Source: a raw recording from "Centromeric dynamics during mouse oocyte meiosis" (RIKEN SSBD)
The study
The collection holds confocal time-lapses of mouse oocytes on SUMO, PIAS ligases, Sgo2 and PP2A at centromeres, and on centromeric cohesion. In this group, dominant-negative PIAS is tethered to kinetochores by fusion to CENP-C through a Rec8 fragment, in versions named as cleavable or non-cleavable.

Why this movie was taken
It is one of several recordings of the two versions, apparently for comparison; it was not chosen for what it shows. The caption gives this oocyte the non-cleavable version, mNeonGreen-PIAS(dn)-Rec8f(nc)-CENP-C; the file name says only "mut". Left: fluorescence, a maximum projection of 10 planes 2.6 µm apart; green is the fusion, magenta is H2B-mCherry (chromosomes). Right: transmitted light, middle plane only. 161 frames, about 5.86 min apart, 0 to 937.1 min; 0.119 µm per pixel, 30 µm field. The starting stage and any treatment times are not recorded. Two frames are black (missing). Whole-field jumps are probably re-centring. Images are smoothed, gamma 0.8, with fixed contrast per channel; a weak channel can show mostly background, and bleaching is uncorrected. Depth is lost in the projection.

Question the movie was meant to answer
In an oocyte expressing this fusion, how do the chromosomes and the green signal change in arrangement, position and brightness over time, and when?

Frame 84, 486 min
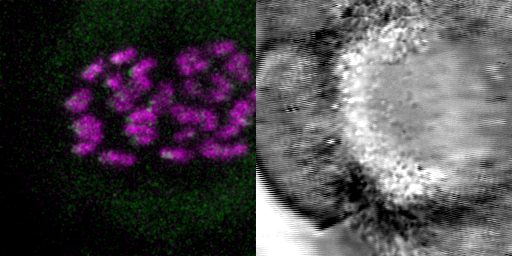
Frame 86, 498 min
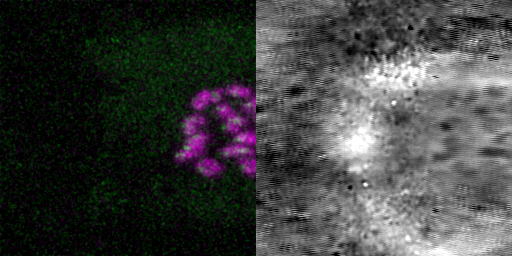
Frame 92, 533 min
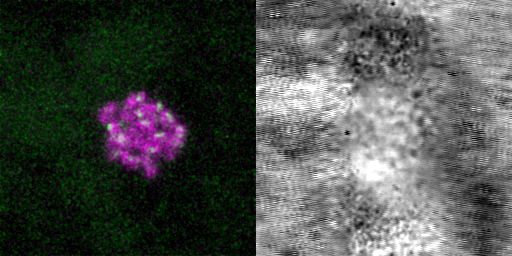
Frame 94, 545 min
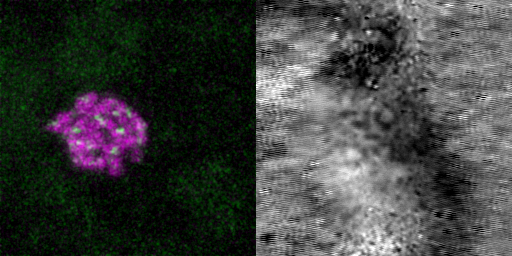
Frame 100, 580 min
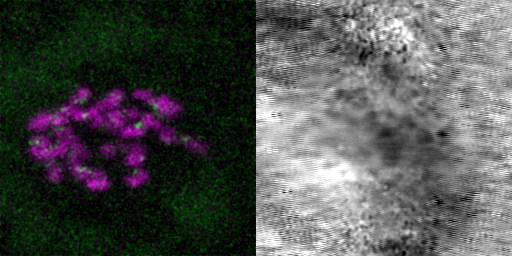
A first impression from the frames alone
Centromeric fusion rebounds in interkinesis, then drops within about 25 min as prometaphase II begins. Seen: after falling through meiosis I, foci become sharp and bright on the packed disc at 521-556 min. They then lose about 60% of summed signal and a third of peak brightness by 580 min, while H2B is unchanged. Notes record the same sequence in two more non-cleavable and two cleavable oocytes, so linker cleavage does not set it. Bleaching cannot make signal rise. Inference: centromeric binding of the CENP-C fusion follows the meiotic cycle. A rule in which high CDK1 activity promotes binding would suit loading at nuclear breakdown but not the rebound when CDK1 should be low, so access and affinity may be controlled separately. Packing of centromeres could add to the rebound.

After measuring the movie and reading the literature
Chromosome-bound PIAS fusion brightens briefly between meiotic divisions
In the four mouse eggs that could be scored, a fluorescent PIAS protein tethered to centromeres brightened on the chromosomes for about half an hour between the two meiotic divisions and then faded; this was clear for the chromosomes as a whole, but clear at the centromere dots themselves in only two eggs, and the cause is untested.

The tests that would settle this were not possible: 3D signal per centromere, FRAP, and CENP-C-only or PIAS-only fusions. The cause is therefore untested. The claim that survives is narrower than the reader's.

Seen. Between its two meiotic divisions a mouse oocyte keeps its chromosomes packed for a short time. In 4 of 4 scorable oocytes (two non-cleavable, two cleavable) green on the chromosomes rises after anaphase I and falls as they disperse for meiosis II. Two more oocytes could not be scored, as the field followed the polar body. In L13 one set after anaphase carries more green (130) than both sets before it (99); the signal peaks at 551 min and loses 57% by 580 min, while H2B changes 4%.

Against 'centromeric' rebound. Focus flux over its local annulus rises clearly in L13 and L36, is within scatter in L37 and flat in L24. Interkinetic foci are dimmer than late-MI foci in all but L13. Much of the summed change is green away from foci, at equal H2B. Some of that is geometry: it partly returns on the L13 MII plate (8.3, against 12.0), and in L37 it does not exceed what packing can give.

Could the projection make it? A maximum projection does not add signal through z, but packing, blur and the clipped black level could raise local brightness. In L13 green rises by a quarter while the disc expands. Packing simulated from dispersed chromosomes reaches net 64-73 against a real 125-145 in L13, and 50-71 against 118-132 in L24, though not to L24's full density. In L24, L36 and L37 the rise does coincide with shrinking area, and L36, L37 and 3D blur were not simulated. Bleed-through is disfavoured by the equally dense L13 MII plate, with net 73. Bleaching cannot make signal rise.

Inferred. The fusion carries PIAS as well as CENP-C. The SUMO/PIAS pathway is needed for pericentromeric cohesin after anaphase I (Ding 2018, cited in PMC12436617); I recall, but could not open, that endogenous PIAS concentrates near centromeres then. PIAS-driven gathering is my best reading, at about 45%. CENP-C exchange remains at about 20%: CENP-C is more mobile in interphase, but CDK1 favours its CENP-A binding (PMC8942963), which predicts the opposite sign. Linker cleavage is not required, as 2 of 2 scorable non-cleavable oocytes show the sequence.

What is left as new is the time course of an artificial fusion in four oocytes, and the likely source paper, unread, may already show it. The deciding test is mNeonGreen-CENP-C alone beside mNeonGreen-PIAS(dn) alone, in raw 3D.

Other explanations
CENP-C-moiety exchange (about 20%): for, focus flux rises in L13 and L36, and CENP-C is more mobile in interphase than in mitosis (PMC8942963). Against: L24 focus flux is flat, interkinetic foci are dimmer than late-MI foci in 3 of 4, CDK1-favoured CENP-A binding predicts the opposite sign, and the coat is unexplained.
General chromatin association after anaphase, by either part (about 15%): for, the coat and near-constant focus sums in L24 and L36; against, L13 and L36 foci rise.
Geometry, blur or depth as main cause (about 12%): for, in L24, L36 and L37 the rise coincides with shrinking area (3942 to 3009, 4038 to 2567, 4921 to 3355 px), and the coat partly returns on the L13 MII plate. Against: in L13 green rises 115 to 146 while area expands 4789 to 5545; simulation gives net 64-73 vs real 125-145 (L13) and 50-71 vs 118-132 (L24, although the simulated areas, 3339-4338 px, stay above the real 2869-3102). Not simulated: L36, L37, z overlap, 3D blur.
Other or mixed causes, about 8%. H2B bleed-through is disfavoured: L13 MII plate has equal H2B mean (104 vs 106) but net 73 vs 130. Linker cleavage is not required (2 of 2 scorable non-cleavable oocytes show it), but may change its size: focus flux fell at anaphase by 59% and 53% in the two cleavable, 42% and 27% in the two non-cleavable oocytes.

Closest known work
Nearest opened: PMC12436617 (passages): cites Ding 2018 for SUMO/PIAS need after anaphase I in mouse oocytes and for unknown targets, and notes that CDK1 may only partly fall between divisions; no fusion intensity. PMC8942963 (passages): CENP-C mobile in interphase, immobile in mitosis, CDK1-dependent CENP-A binding; chicken DT40, no interkinesis. PMC8629431 (passages): eGFP-CENP-C with H2B-mCherry in mouse oocytes as marker; passages give no intensity trace. PMC9194678 (passages): SUMO/PML around meiotic chromosomes; no interkinesis course. Not opened: Ding 2018, which is closer than all of these. Left as new against the opened papers: only the measured time course of this artificial fusion in four oocytes.

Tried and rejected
A wide background ring (7-14 px) gave negative diffuse values in late L24 because the spindle zone is darker than cytoplasm; replaced by 5-9 px. Packing simulated for L13 and L24 by maximum and sum compositing, rejected as main cause there. L25 and L7 abandoned because the tracked set changes. My first version said foci rise in L13, L36 and L37 and gave geometry 8%; on rechecking a check, L37 is within scatter and L24 flat, so the focal claim is narrowed and geometry raised. PMC6891089 is not in the open collection; PMC9656630 has no match.

